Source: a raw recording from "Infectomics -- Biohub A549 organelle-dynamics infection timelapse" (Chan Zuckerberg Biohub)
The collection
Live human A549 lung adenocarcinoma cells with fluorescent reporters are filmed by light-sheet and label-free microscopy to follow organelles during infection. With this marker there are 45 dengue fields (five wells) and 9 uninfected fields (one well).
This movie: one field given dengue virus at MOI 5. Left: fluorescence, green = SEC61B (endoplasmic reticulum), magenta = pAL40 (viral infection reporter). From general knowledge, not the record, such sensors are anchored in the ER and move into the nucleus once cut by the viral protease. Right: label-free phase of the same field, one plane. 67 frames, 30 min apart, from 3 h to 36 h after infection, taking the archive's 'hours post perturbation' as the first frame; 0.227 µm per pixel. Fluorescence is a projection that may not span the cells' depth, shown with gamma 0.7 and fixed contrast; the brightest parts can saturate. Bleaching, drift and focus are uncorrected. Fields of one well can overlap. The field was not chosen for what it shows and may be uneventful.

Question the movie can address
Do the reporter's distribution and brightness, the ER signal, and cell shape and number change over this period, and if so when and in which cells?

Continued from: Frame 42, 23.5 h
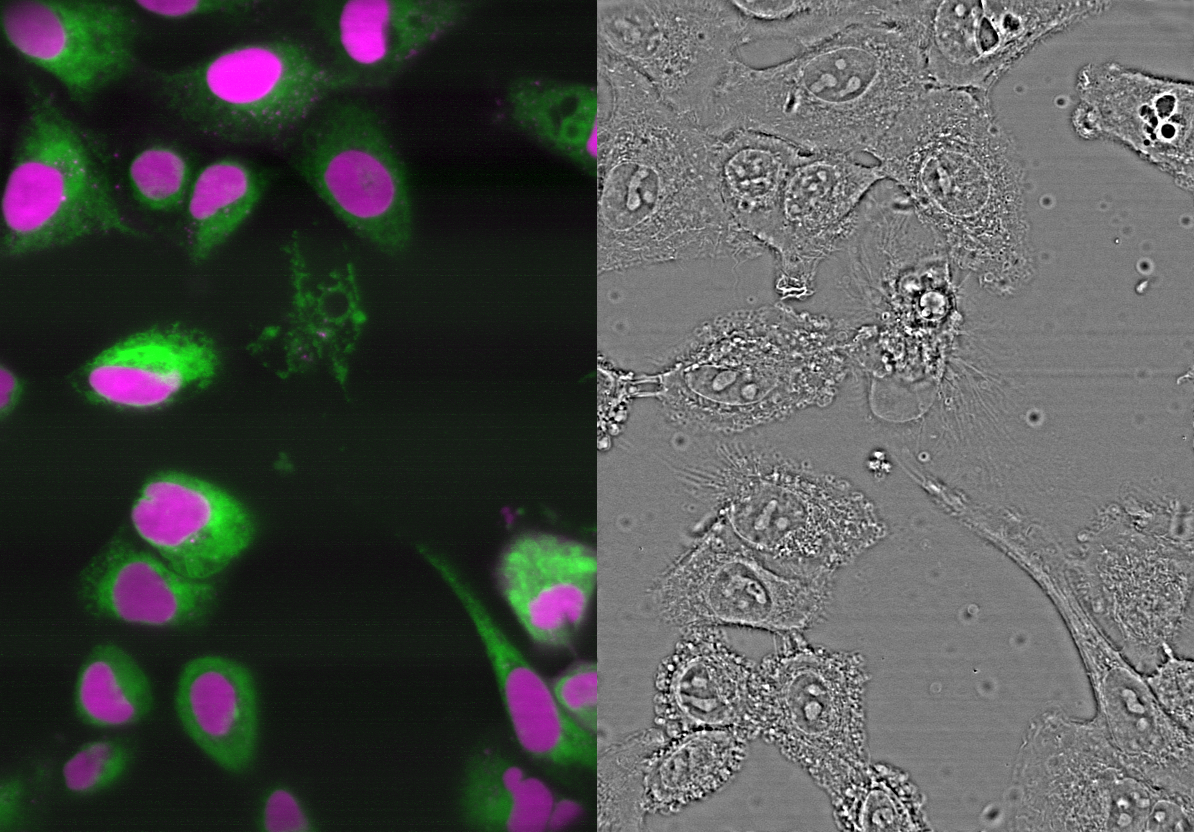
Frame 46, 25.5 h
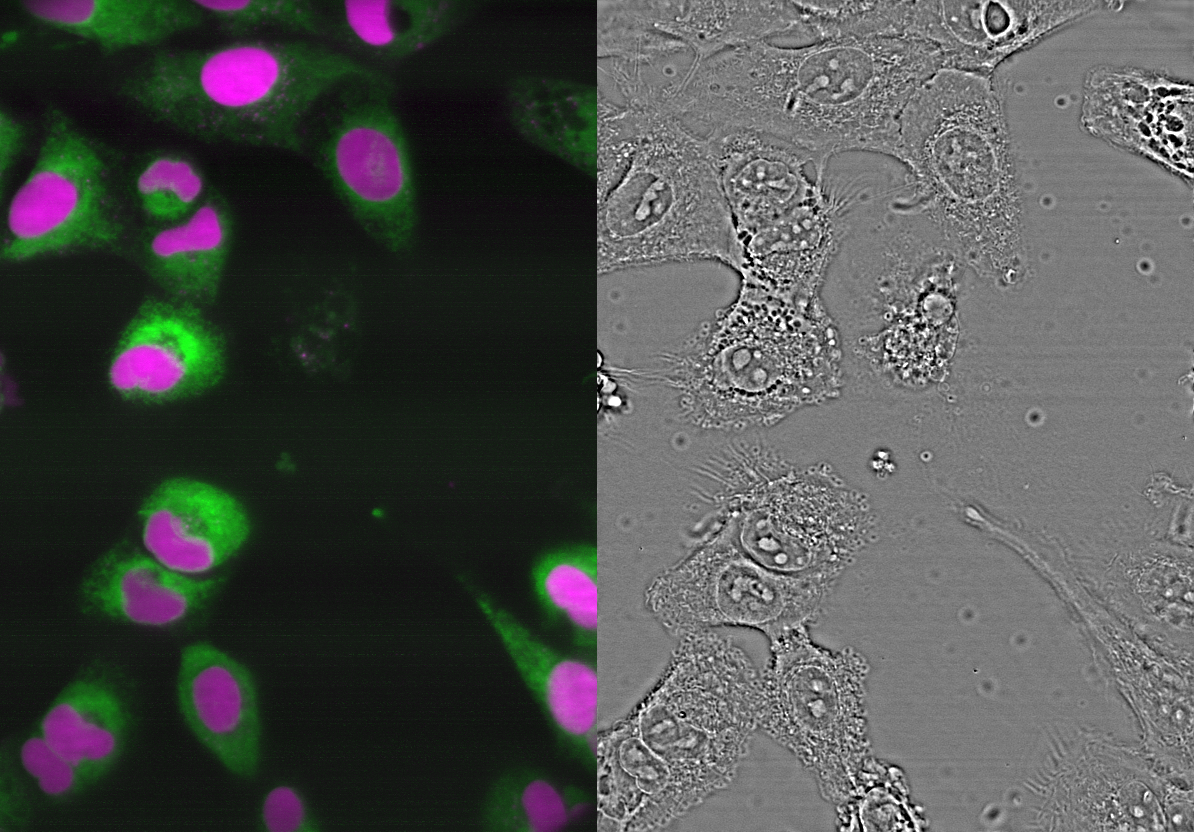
The dead binucleate cell now loses its ER label. Its SEC61B network fades steadily from 24.0 h and is barely visible by 25.5 h, though a granular corpse remains in phase. The reporter protein is probably degrading or being lost with fragmenting membrane. A few pAL40 puncta outlast it, fitting degradation-resistant lysosomal cargo or aggregates.

The oval cell's daughters settle into interphase: their reporter-filled nuclei go from rounded at 23.5 h to notched and bent by 25.5 h, one around a compact SEC61B mass. The lower bright daughter's nucleus also curves around its dense ER. Packing and cell shape still explain these folds, though viral membranes could contribute.

The lower-left daughters stop blebbing between 24.0 and 24.5 h and flatten. Their nuclei come together and phase no longer shows a border between the cells, so they may overlap closely or have re-fused through an incomplete abscission. The upper bright daughter compacts and its bridge to the left-edge cell thins by 25.0 h; that neighbour's nucleus leaves view while pAL40-filled, SEC61B-poor blebs bulge from its edge, suggesting it is dying. In the vacuolated right-edge cell, a few large vacuoles give way to many small ones by 25.5 h.

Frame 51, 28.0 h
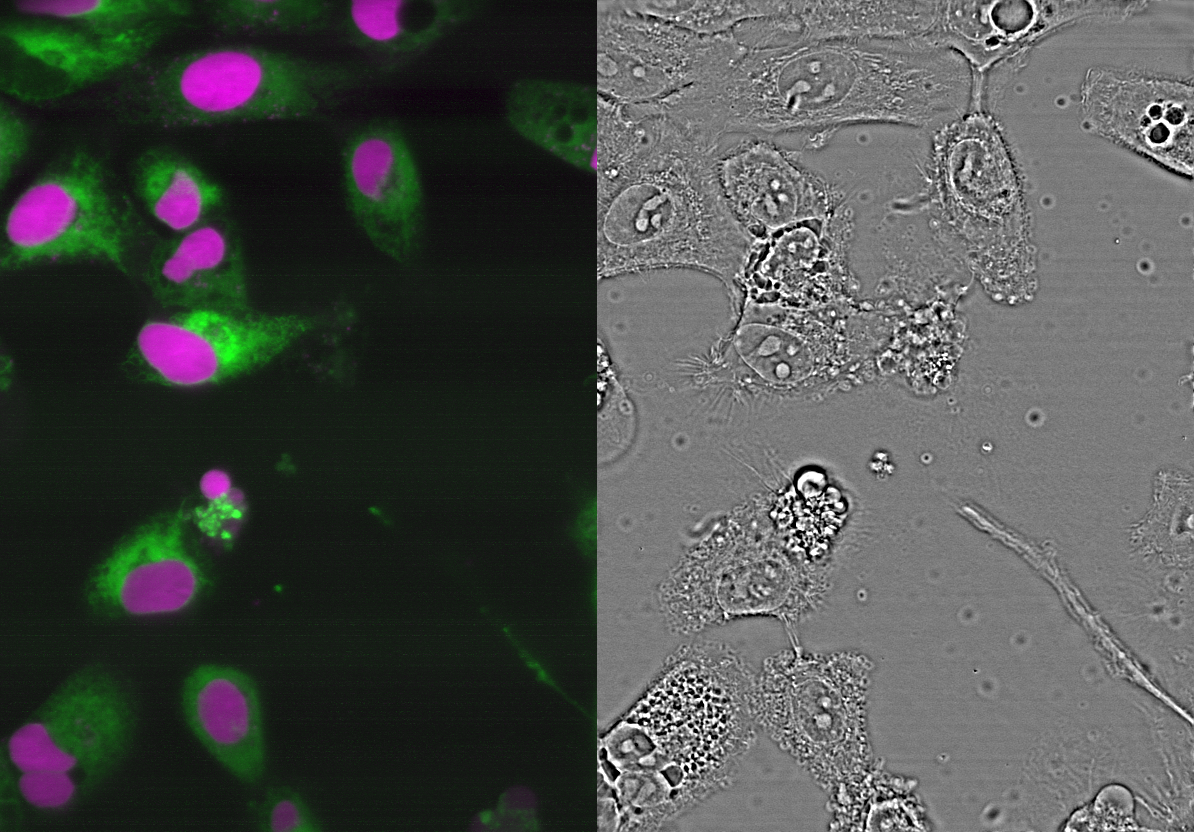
The lower bright daughter dies, this time a cell strongly positive for reporter. It is spread at 25.5 h, contracts and blebs by 26.0 h, and by 26.5 h its ER has broken into SEC61B-rich beads while pAL40 is confined to separate, SEC61B-poor bodies. These round up and stay bright to 28.0 h, so some soluble reporter remains enclosed, unlike in the binucleate cell. Apoptotic fragmentation is likely. A second reporter-positive cell at the lower edge fragments by 26.5 h, and its corpse carries a swollen bleb by 28.0 h. The left-edge cell also fails: a pAL40-filled balloon swells from it by 26.5 h and fades by 28.0 h while its shell persists in phase, as if soluble reporter leaked out.

Deaths are therefore accumulating, and virus-induced killing becomes more plausible. But the upper bright daughter, from the same mother, survives. From 26.0 to 27.5 h its SEC61B condenses into a thick perinuclear ring around a core that phase shows granular rather than vacuolar, while vacuoles crowd its periphery; by 28.0 h the ring loosens and ER extends toward the old corpse. Flaviviruses can concentrate ER into perinuclear replication compartments (PMC10754076), so viral remodelling is possible here, but this movie cannot separate it from packing.

An oval-cell daughter vacuolates too, and the lower-left pair fills with vacuoles by 27.5 h, perhaps from endosomal or ER stress. The SEC61B-positive tail left by the departing spindle-shaped cell thins.

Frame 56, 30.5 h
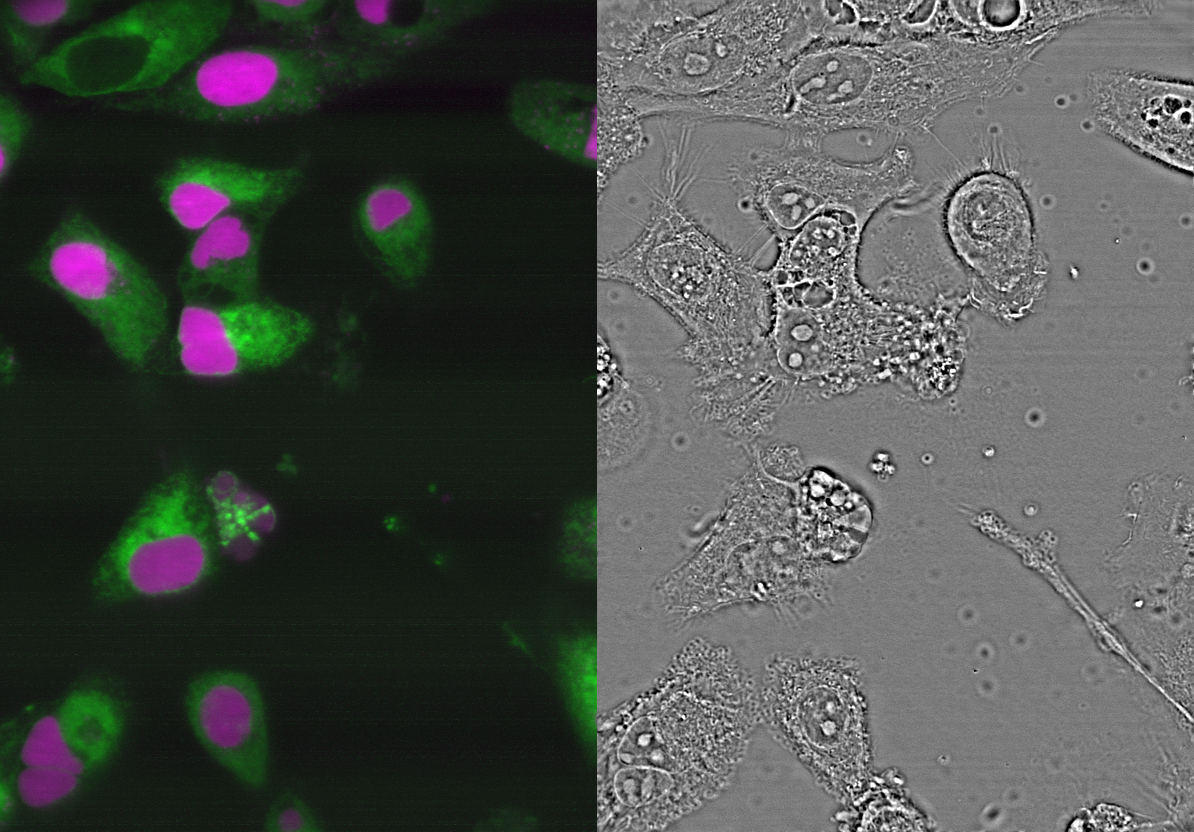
The dead bright daughter moves from apoptotic fragmentation toward lysis. Its bright pAL40 body disappears within 30 min, by 28.5 h, probably because its membrane ruptures and soluble reporter escapes. From 29.5 h the remaining compartments swell and hold only faint pAL40, while SEC61B persists as beads between them. The lower-edge corpse also loses its swollen bleb by 28.5 h. Without phagocytes to clear corpses, secondary necrosis is plausible.

I see no new death. The lower-left pair loses nearly all its vacuoles between 28.5 and 29.0 h, showing that even extensive vacuolation can reverse. Its SEC61B then condenses into a ring beside the two nuclei around an ER-poor core where phase shows no vacuole; a centrosome and Golgi region or a viral compartment could fill it. The surviving bright daughter's nucleus becomes notched again against its ER mass.

The fan-shaped cell, now isolated to its upper right, loses its tether by 29.0 h and rounds, still retaining nuclear pAL40; detachment, early mitosis or stress could explain this. At the upper left, SEC61B outlines a nucleus without detectable pAL40. That cell's cytoplasm is also at background in the reporter channel, although uncut reporter would label its ER, so it probably does not express the reporter and says nothing about its infection.

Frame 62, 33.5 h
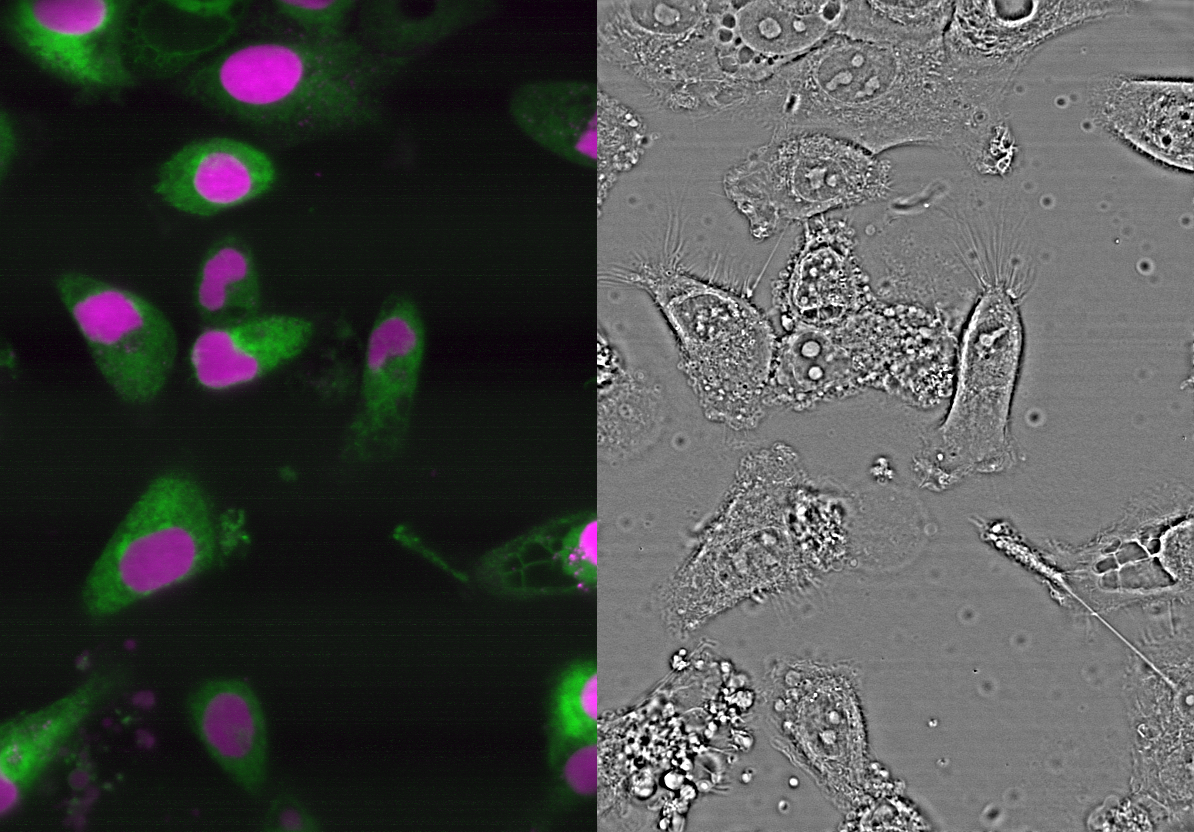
The lower-left pair dies only about 2.5 h after clearing its vacuoles, so that recovery did not protect it. Still spread at 31.0 h, with its ER drawn into a compact ring, it becomes a rounded, blebbing mass by 31.5 h and shatters by 32.0 h; its nuclear pAL40 scatters into small bodies and SEC61B fades. Both nuclei enter the same contracting mass, so both daughters died together, perhaps as one re-fused binucleate cell. Fast contraction and fragmentation suggest apoptosis. Virus-induced killing remains plausible, though nothing in this movie reports its cause.

The older bright-daughter corpse gives stronger evidence for secondary necrosis: a pAL40-filled compartment balloons by 31.5 h, then loses the reporter by 32.0 h while a faint shell persists in phase, so its membrane probably became leaky.

The isolated fan-shaped cell elongates, spreading a front and leaving retraction fibres behind, so early mitosis is now unlikely; its nuclear pAL40 falls by about a third as it spreads. The oval cell's daughters separate, and the upper nucleus becomes smoothly oval. A cell entering opposite carries large vacuoles with SEC61B-positive ER threaded between them.

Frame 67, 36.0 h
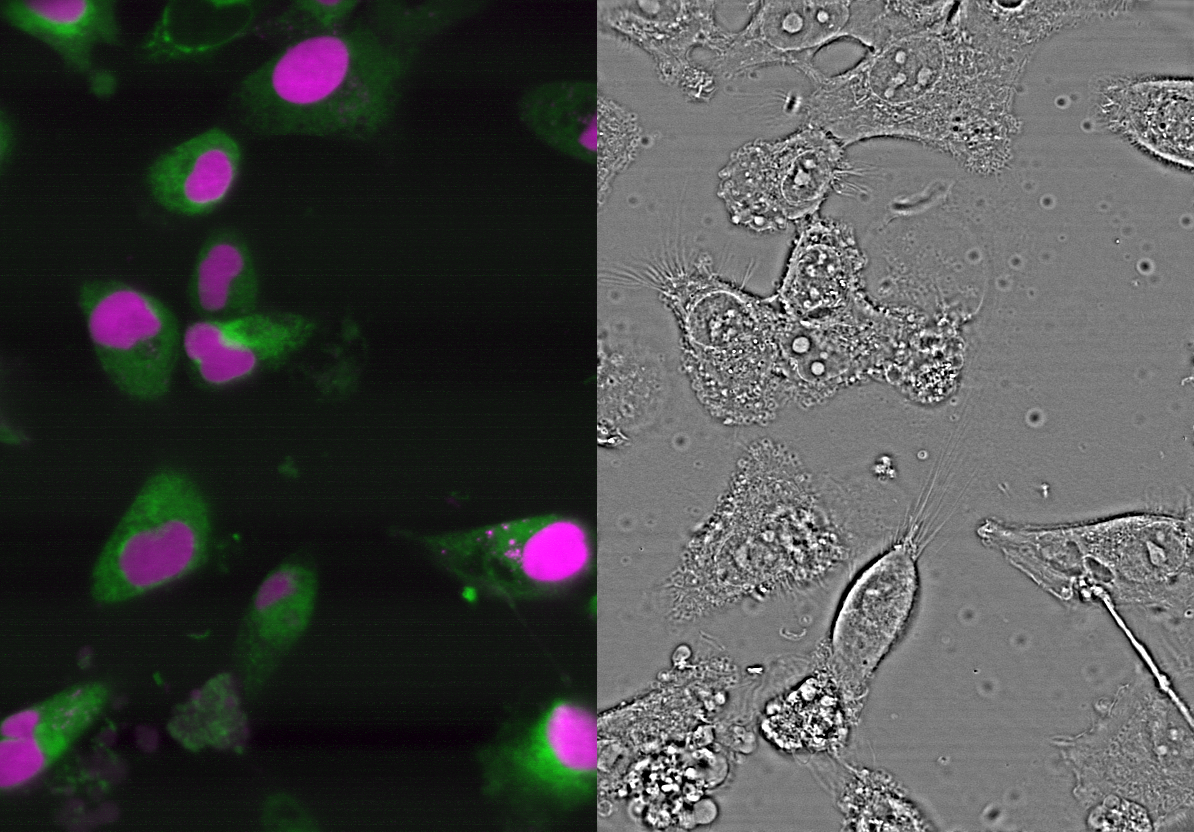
Another reporter-positive cell dies, at the lower edge between the shattered remains and the neighbouring corpse. It is the once small, rounded cell that filled its nucleus late, near 14.5 h. Still spread at 33.5 h, it is round and blebbing by 34.0 h with pAL40 still in its nucleus. By 34.5 h the nuclear signal is lost, leaving granular SEC61B and a few small pAL40 bodies. This again suggests apoptosis progressing to membrane or nuclear breakdown. Its nucleus was only moderately positive, while several brighter cells survive, so signal strength still does not predict death.

The isolated fan-shaped cell retracts its rear by 34.0 h, then crawls steadily to the new corpse, leaving retraction fibres. The opposite cell's vacuoles shrink and largely collapse by 36.0 h despite its intensely positive nucleus.

A live, bright-ER cell at the lower left shows two pAL40-filled nuclear profiles. It already lay beside the lower-left pair before they shattered, so it is a neighbour that moved in and not a surviving daughter. The upper-left cell still lacks pAL40, in its nucleus and its ER. Most visible cells thus end reporter-positive, with deaths scattered; their viral cause remains plausible but unproven.

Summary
These A549 cells carry an ER marker, SEC61B, and a reporter, pAL40, that starts in an ER-like pattern and probably stays there until dengue protease cuts it and its soluble fragment enters the nucleus. At 3–7.5 h nuclei are dim. From 8–9 h pAL40 leaves the cytoplasm and fills nuclei, clearly in several cells by 9.5 h, in slower cells by 13.5–14.5 h, and in most by 17 h. Two uninfected fields show no such shift to 36 h, and a similar sensor moves from about 8 h (PMC9640912). The stagger probably reflects infection timing or reporter expression.

Positive cells keep migrating and dividing. pAL40 disperses at mitosis and refills daughter nuclei within about an hour. SEC61B mostly follows cell shape, packing beside notched nuclei and loosening as cells spread; perinuclear rings at 26–27.5 h and near 30 h could be viral remodelling or packing.

Deaths begin at 22.5–23.5 h with the binucleate cell and recur near 26–27 h (three cells), 31.5 and 34 h. Contraction, blebbing and fragmentation suggest apoptosis, and later reporter loss suggests membrane rupture. Many positive cells survive to 36 h.

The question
Yes for the reporter: cytoplasmic pAL40 relative to SEC61B falls from about 0.69 at 3 h to 0.43 at 12 h and 0.25 at 18 h, but stays near 0.5–0.6 in the uninfected fields. Nuclear signal peaks around 19–21 h; several bright nuclei then dim. One upper-left cell lacks pAL40 in ER and nucleus alike, so it probably does not express it.

SEC61B signal falls by about half here and similarly in uninfected fields, so I see no infection-specific ER expansion; bleaching is the likely cause. Shape changes most in death (22.5–23.5, 26.0–26.5, 31.5–32.0 and 34.0–34.5 h). Cells cover about 0.5 of the field at 3 h, 0.7 at 18–21 h and 0.6 at 36 h, while two uninfected fields become nearly confluent; another infected field still reached 0.9, so this varies. Sampled uninfected phase frames showed no lasting corpses. Viral killing is plausible, but nothing here reports cause of death.

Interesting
1. Daughters can inherit reporter. The bright central cell's daughters refill their nuclei by 10.5 h; the edge and oval cells' daughters do so by 23.5 h. The upper-edge daughters differ: their mother stayed dim and they brighten for hours after 15.5 h, which suggests new cleavage. I am confident of the refilling, less so of its source. Division could inflate counts of newly infected cells. Blocking protease just before mitosis, with viral RNA staining, would separate inheritance from new cleavage.

2. Fate diverges between sisters. The lower bright daughter dies near 26 h, while its sister remains alive to 36 h; brighter cells elsewhere outlive moderate ones. Viral load or apoptotic threshold may matter more than reporter level. The divergence is clear, its cause unknown. Lineage tracking with caspase and viral RNA probes, against uninfected fields, would test it.

3. SEC61B-poor vacuoles swell and collapse, often within hours. The lower-left pair clears its vacuoles by 29.0 h, gathers its ER into a ring, then dies by 31.5–32.0 h with both nuclei in one mass; the upper bright daughter passes through vacuoles and a ring and lives. Occasional vacuoles occur in uninfected cells too. Reversibility is clear, the link to virus or death weak. Dextran uptake, endosomal markers and viral RNA labelling would help.

